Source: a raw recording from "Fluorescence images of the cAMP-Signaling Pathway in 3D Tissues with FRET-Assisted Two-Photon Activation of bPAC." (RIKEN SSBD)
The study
2pabPAC fuses the light-activated adenylyl cyclase bPAC to mTFP1, which absorbs two-photon light and passes the energy to bPAC, so that cAMP production can be aimed at chosen cells. PKA activity is read with the FRET sensor Booster-PKA in MDCK cysts and mouse liver.

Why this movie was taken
It is a control, mouse liver (hepatocytes in vivo, inferred) with the sensor but no 2pabPAC, for comparison with livers carrying 2pabPAC or its Y72L mutant. Left: sensor brightness (grey). Right: smoothed acceptor/donor ratio (channel identity inferred) over the baseline median, blue 0.85 to red 1.45 or more; higher means more PKA activity. Two-photon imaging at 1040 nm, mean of 5 central planes 2 µm apart, 0.530 µm/pixel. Three runs of 5 frames, about 30 s apart: baseline, 0-121 s; after local two-photon stimulation of 3 cells (per file name), 213-333 s; after whole-field one-photon light (mercury lamp, inferred), 392-513 s. A black frame marks each pause, when light was presumably given; exact times, doses and targets are unknown. Motion and bleaching are uncorrected, so the ratio can shift slowly.

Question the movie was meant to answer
Without 2pabPAC, does the PKA sensor ratio change after either light stimulus, and if so where and when?

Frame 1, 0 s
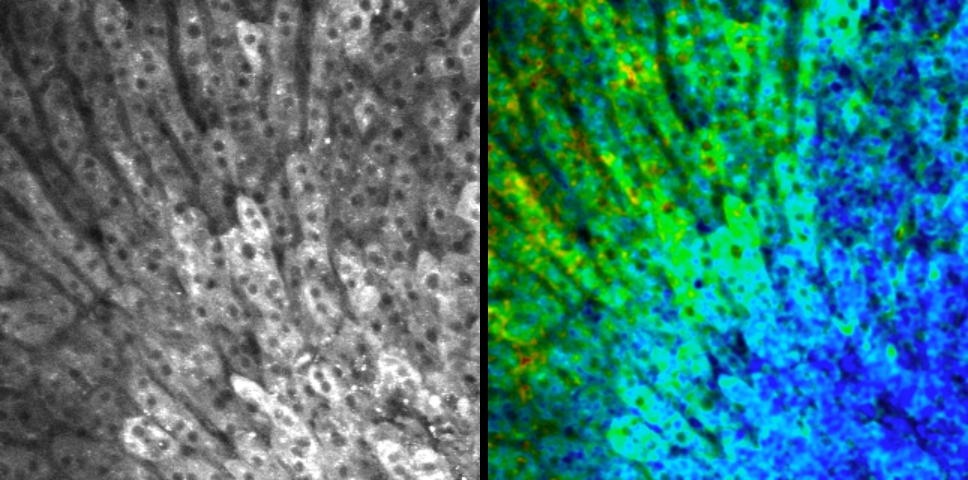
The tissue is liver parenchyma, where hepatocytes line up in plates, many showing two nuclei, and the dark channels between plates are blood sinusoids. The Booster-PKA sensor fills the cytoplasm and leaves the nuclei dark, so the ratio reports mainly cytosolic PKA; its brightness varies from cell to cell, meaning uneven sensor levels rather than uneven activity. In liver generally, glucagon or adrenaline acts through Gs-coupled receptors to raise cAMP, which frees PKA's catalytic subunits to drive glycogen breakdown and gluconeogenesis, while phosphodiesterases and phosphatases reset the system. These hepatocytes lack 2pabPAC, so light has no engineered cyclase to drive; the experiment asks whether light alone, by heating, damage or an effect on the fluorophores, can shift the ratio.

No stimulus has yet been given, and the resting ratio is already uneven, highest in the plates on one side of the field and falling gradually to its lowest on the opposite side. Lobular zonation of metabolism or hormone response could contribute, but the smooth slope across many cells may equally reflect depth, wavelength-dependent scattering or uneven detection. A single frame cannot separate these, so each region must serve as its own baseline.

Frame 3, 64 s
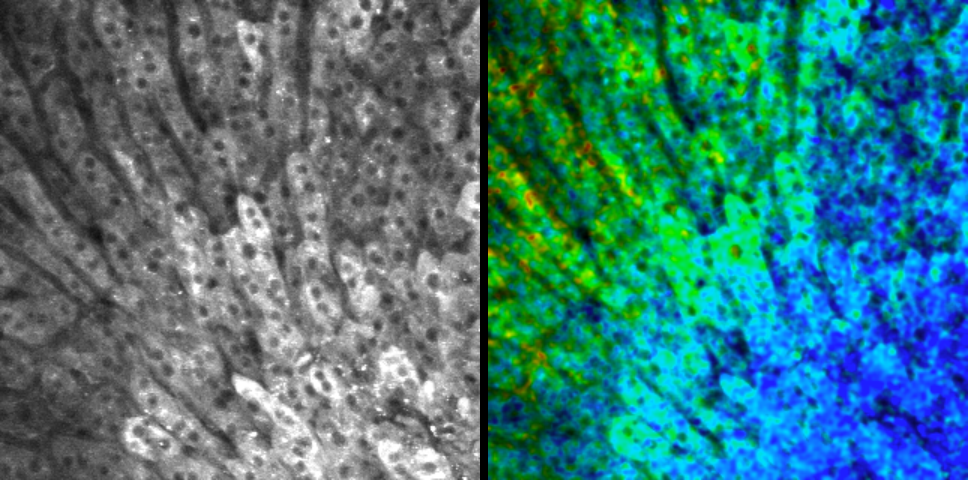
The hepatocytes stay at rest, with no plate or individual cell showing a sustained rise in PKA activity over this first minute. A steady cytosolic ratio is what one expects when basal cAMP synthesis is balanced by phosphodiesterases, and PKA phosphorylation of the sensor by phosphatases. The repeated 1040 nm imaging scans also cause no obvious activation by themselves.

The highest-ratio specks in the dimmer plates change place from frame to frame without filling whole cells, so they are probably noise from weak sensor signal rather than local bursts of PKA. The field as a whole reads about 0.01 lower by 64 s, a slow fall that bleaching or slight motion could explain. The slope across the tissue holds its position instead of spreading, which argues against a hormone response sweeping through the plates, but does not separate stable zonation from optics.

Hepatocytes, nuclei and sinusoids keep their arrangement, so the same cells can serve as their own baseline. One small bright body, about 9 µm across, does travel: it moves about 7 µm along the edge of the plates beside a vessel, on the low-ratio side. That size and pace suit a leukocyte crawling in a sinusoid, as liver NKT cells are known to do (PMC7527534), but no marker here identifies it.

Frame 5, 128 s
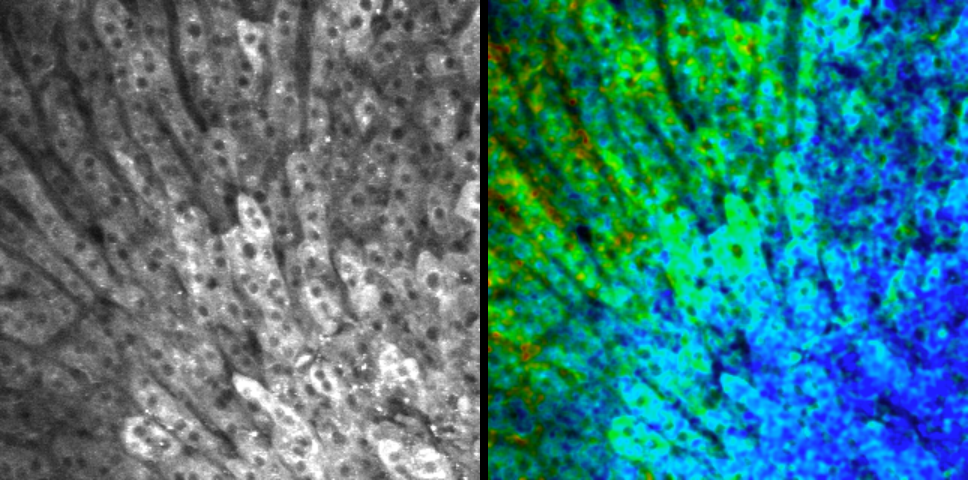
The hepatocytes end the baseline still at rest: no cell or plate shows a sustained rise in PKA activity, so any later response must exceed this two-minute range. The slope across the tissue stays in place.

The change that does appear is a slow fall in the ratio, by about 0.015 over the field since the start and by about 0.03 in the strongly expressing central cells, with the low-ratio side almost level. A falling ratio would mean phosphatases slightly outpacing PKA, but a gradual decline through evenly spaced scans is more likely bleaching or motion. Some nuclei and sinusoid edges come into view or sharpen by 128 s, which suggests that the tissue moved slightly through the focal planes, perhaps with breathing or blood flow, so slightly different parts of the cells are sampled. This drift runs opposite to PKA activation, so it should not mimic a light response, though it could hide a very small one.

The small bright body keeps moving along the plate edge, now at about 16 µm per minute, and reaches the flank of a strongly expressing hepatocyte group. Its neighbours stay in place, so it is probably a migrating cell rather than tissue drift. It moved before any stimulus light.

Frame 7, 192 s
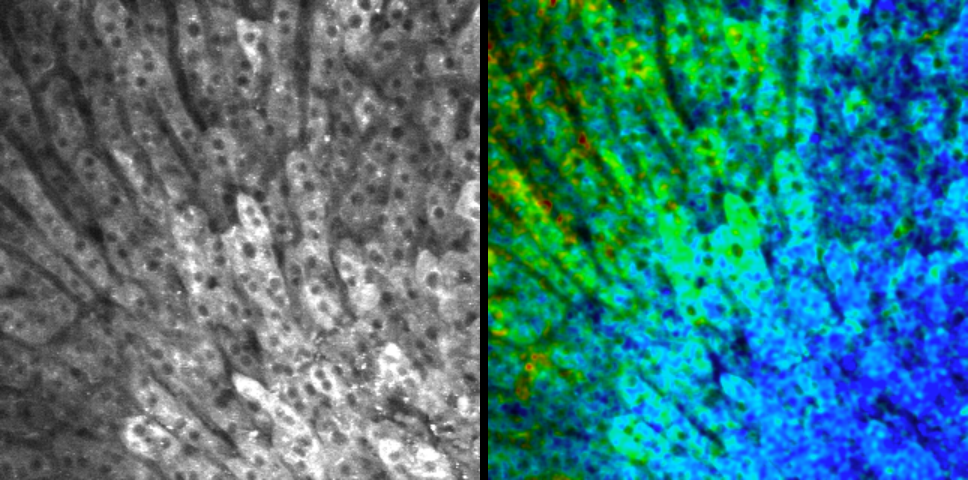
The hepatocytes show no PKA response in this first image after the local two-photon stimulus, which by the recording schedule falls near 213 s. No group of three cells, or any single cell, stands out with a higher ratio than its neighbours, and the strongly expressing central cells stay close to their late-baseline values. This fits cells with no light-driven cyclase, where cAMP should still be set by endogenous synthesis and breakdown. One early image cannot exclude a slower or brief response, and the targets are unknown.

Much of the high-ratio side reads slightly lower, continuing the baseline drift. The decline is broad rather than centred on a few cells, so motion or bleaching is more likely than a fall in PKA activity. Plates, nuclei and sinusoids remain intact, with no swelling or new bright scar to suggest that the stimulus injured cells.

The small bright body, probably a crawling leukocyte, has advanced about 11 µm across the pause and now lies over the tip of the bright hepatocyte group. A second, rod-shaped bright body beside a sinusoid, which had stayed put through baseline, is gone; it may also be a mobile cell, or simply out of focus.

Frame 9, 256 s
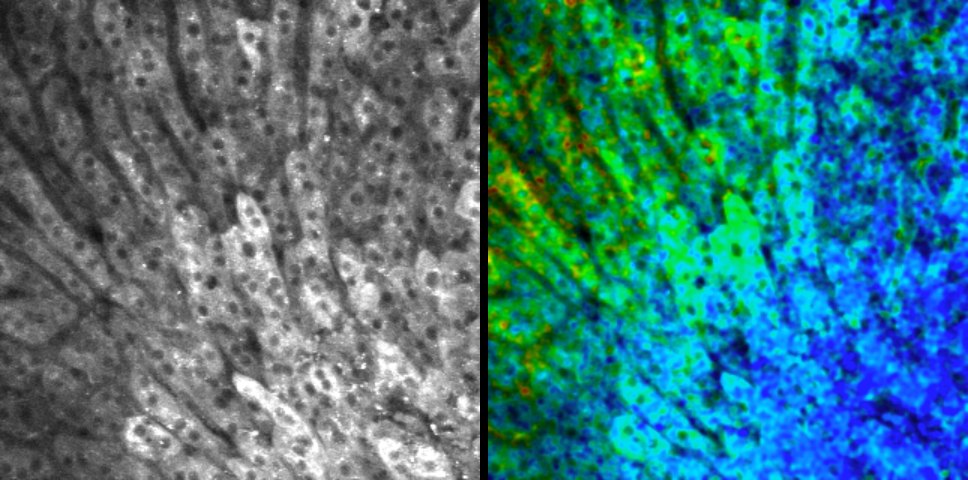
The hepatocytes still show no PKA response about a minute after the local two-photon stimulus (near 273 s by the recording schedule). No cell or small group rises and stays up across the three images since the light. The strongly expressing central cells hold their ratio to within the flicker seen at baseline.

This makes a delayed response less likely than the first image could. In neurons, a bPAC flash raises cAMP within about 2 s, and with the bPAC-derived PACmn, PKA activity read by Booster-PKA peaks at about 2 min (PMC8522238), so a response should be under way by now even if not complete. Hepatocytes are also coupled by gap junctions, and cAMP can pass such channels in other tissues (PMC12704752), so a strong local source might have spread to neighbours, but no such halo appears. The simplest reading is that the light did not engage endogenous cyclases enough to outpace phosphodiesterases and phosphatases.

Small patchy shifts, up in some places and down in others, accompany nuclei and sinusoid edges changing focus, so they probably reflect tissue motion. The plates remain intact, with no sign of injury, and the probable leukocyte has slowed to about 4 µm per minute.

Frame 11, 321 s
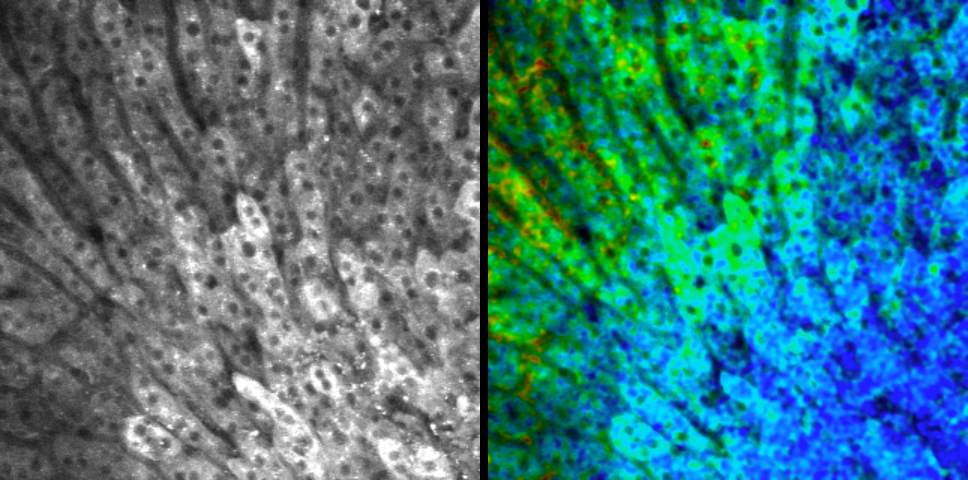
The hepatocytes finish the two minutes after the local two-photon stimulus (near 333 s by the recording schedule) without a PKA response. No trio of cells rises above its neighbours, and the brightest central cells, where the ratio is most reliable, stay close to their earlier values. A liver cell group responding clearly to cAMP should by now stand out from its surroundings, and none does.

Some plates beside the central cells and patches toward the low-ratio side read about 0.01 higher in the last image, while the high-ratio side reads slightly lower. The field as a whole is level with the earlier images of this run, so these opposite shifts lie within the flicker and coincide with nuclei and sinusoid edges changing focus; tissue motion is the likeliest cause. The downward drift of the baseline has largely flattened, which leaves a steady reference for the next stimulus.

The plates show no obvious injury. The probable leukocyte moves about 7 µm further over this minute and comes clear of the bright hepatocyte group, so the tissue and its mobile cells still behave as living tissue after the light.

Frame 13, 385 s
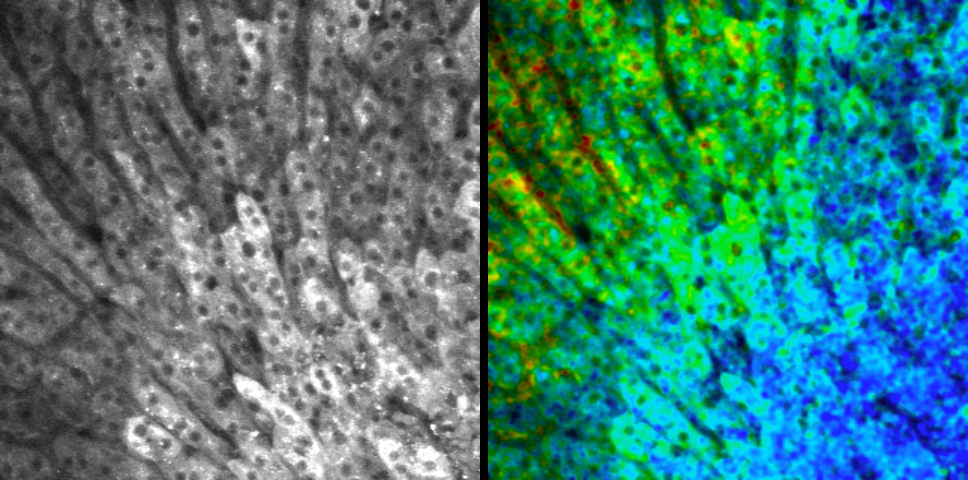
The hepatocytes step up together to a slightly higher PKA-sensor ratio in this first image after the whole-field light (near 392 s by the recording schedule). The median rises by about 0.04 in one step, more than twice the whole baseline drift and opposite to it, whereas the previous pause, with local light only, brought no such jump. The strongly expressing central cells, their neighbours and the high-ratio plates all rise, and the low-ratio side rises too, by about half as much. No trio of cells leads.

A rise in PKA activity throughout the tissue, perhaps from the animal's own hormonal or nerve input coinciding with the pause, remains possible, but nothing in these cells is known to couple this light to cAMP. The lamp may instead have acted on the sensor: bleaching or photoswitching more donor than acceptor would raise the ratio without any signalling. Two features favour such a direct effect: the rise is nearly the same in strongly and weakly expressing areas, and it is present even over nuclei and sinusoids, although smoothing blurs these. Sensor brightness shows no loss, so bleaching must be small or limited to one fluorophore. Nuclei change focus with tissue motion, but motion alone should not lift almost the whole field at once.

Whether the rise grows, holds or fades will help separate these. The plates remain intact.

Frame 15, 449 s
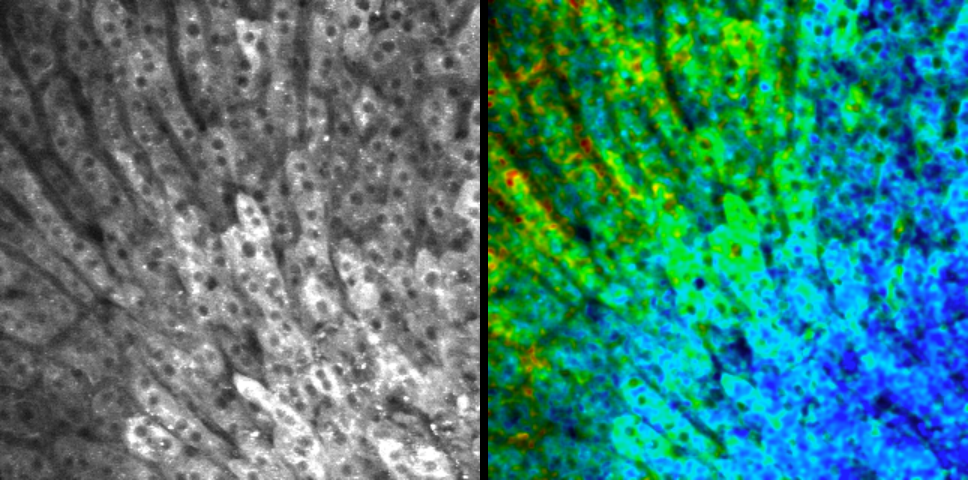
The hepatocytes keep the raised ratio about a minute after the whole-field light (near 453 s by the recording schedule), with no growth. The strongly expressing central cells hold the level of the first post-light image; the high-ratio plates fluctuate, with some of their highest patches slightly lower, and the low-ratio side also stays above its earlier level. No cell or trio pulls away from its neighbours, and no wave crosses the plates.

Lack of growth alone does not exclude cAMP, because a brief burst of cyclase activity could peak before the first image. Such a pulse, however, should then subside as phosphodiesterases clear cAMP and phosphatases reset the sensor: in neurons, PKA activity after a bPAC-type flash peaks at about 2 min and returns to baseline in about 10 min (PMC8522238). Here about nine-tenths of the step remains after a minute, and it stays small and field-wide. This fits a lasting effect of the lamp on the sensor, such as unequal bleaching, although a modest new balance between PKA and phosphatases would look the same.

Nuclei and sinusoid edges still change focus, so motion also contributes to the patches. The plates remain intact, with no obvious light damage, and the probable leukocyte now hardly moves.

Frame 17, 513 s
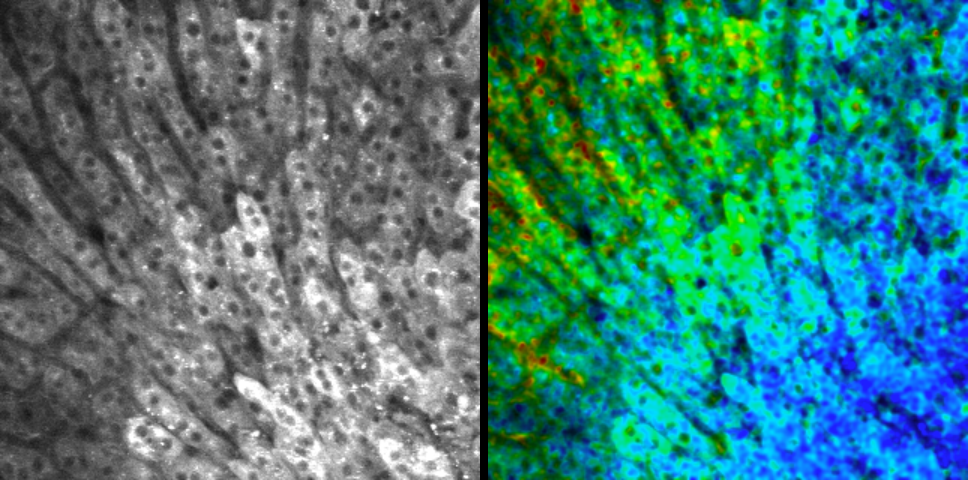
The hepatocytes finish the two minutes after the whole-field light with a ratio still slightly above its pre-lamp level, and with no PKA response that builds or spreads. About four-fifths of the step of roughly 0.04 remains at 513 s, and most of it is still there in the strongly expressing central cells. The rest has faded slowly, by no more than the drift seen at baseline. A strip of high ratio appears in weakly expressing plates on the high-ratio side in the last image only, so noise or motion is likelier than local PKA activation.

Across the three runs, the local two-photon light produced no rise in any cell or group. The whole-field light was followed by a small, abrupt and lasting rise across nearly the whole field, without a leading cell or wave. Its even spread and slow fading suit a direct effect of the lamp on the sensor better than a pulse of cAMP, but a single ratio cannot settle this. Endogenous cAMP synthesis and breakdown probably stayed near balance, so a much larger rise in 2pabPAC livers under matched light could reasonably be credited to the cyclase, after allowing for this small offset.

Uncorrected motion and bleaching leave room for a small change, and without a positive stimulus here, such as glucagon, this animal's recording does not itself prove that the sensor could respond. The plates remain intact.

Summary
Hepatocytes set PKA activity by balancing cAMP synthesis against phosphodiesterases, while phosphatases reverse PKA's phosphorylation of targets, including the cytosolic Booster-PKA sensor. These cells lack 2pabPAC, so light has no engineered cyclase to drive.

During baseline (0-121 s by schedule; labels 0-128 s), the ratio stayed near rest, drifting down by about 0.015 over the field. After local two-photon stimulation (213-333 s; labels 192-321 s), no trio of cells rose, no halo spread and the field stayed level. After whole-field light (392-513 s; labels 385-513 s), nearly the whole field stepped up by about 0.04 in the first image, about half as much on the low-ratio side. The step did not grow, and about four-fifths of it remained two minutes later. The slope in ratio across the tissue persisted throughout, and plates, nuclei and sinusoids stayed intact, while one small bright cell-sized body travelled along the plates. The hepatocytes therefore appear to have remained near their resting balance, with slow drift and motion, plus a step that is probably a direct lamp effect on the sensor.

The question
Without 2pabPAC, the two-photon light gave no PKA response in any cell or group: labels 192 to 321 s stay within baseline flicker. After the whole-field light, the ratio does change, everywhere at once and by the first image (385 s), but by only about 4%, and it holds through 449 and 513 s.

In the two 2pabPAC livers of the same set, the same kind of local light raised a compact cell cluster by about 0.3-0.4 in the first image. Whole-field light raised responding areas by about 0.3, and the rise then lost about half its size in two minutes. In the two Y72L livers, whole-field light raised the field by 0.2-0.3 and about 60% was lost over the same time. The control's step is far smaller, more even and slower to fade.

The movie answers the question well for large responses: none occurs. It cannot decide whether the small whole-field step is sensor photophysics or a slight rise in PKA, because motion and bleaching are uncorrected, exact light times are unknown, and no positive stimulus was given to this animal. The sensor clearly can respond in the other livers. The step is a reason to subtract this control from the whole-field data.

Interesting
1. The ratio slopes smoothly across the plates and keeps its direction. It could reflect lobular zonation of basal PKA activity, but optics are at least as likely; my confidence in zonation is low. A phosphorylation-dead sensor should abolish a biological slope, and staining for glutamine synthetase would locate the central vein.

2. Strongly and weakly expressing hepatocytes lie side by side with sharp borders. Some bright cells, but not those on the low-ratio side, read about 0.01 above their surroundings. The mosaic expression is clear, perhaps from transgene silencing or ploidy. A true link to PKA is doubtful, since background light can bias dim cells. Background-corrected lifetime imaging, with ploidy measured in the same cells, would test this.

3. Bright granules cluster in some regions, notably on the low-ratio side. They may be lysosomes with lipofuscin or sensor aggregates, or belong to Kupffer cells; I am unsure which. Imaging sensor-free liver and labelling lysosomes and macrophages would distinguish these.

4. A bright body 6-9 µm across travels nearly 50 µm along the plates on the low-ratio side, at up to about 16 µm per minute during baseline, then slows after the first pause and almost stops by the third run. It is probably a leukocyte crawling in a sinusoid, as liver NKT cells do (PMC7527534). With one cell, the slowing cannot be tied to the light. Labelling leukocytes and endothelium, with unlit controls, would identify it and test this.

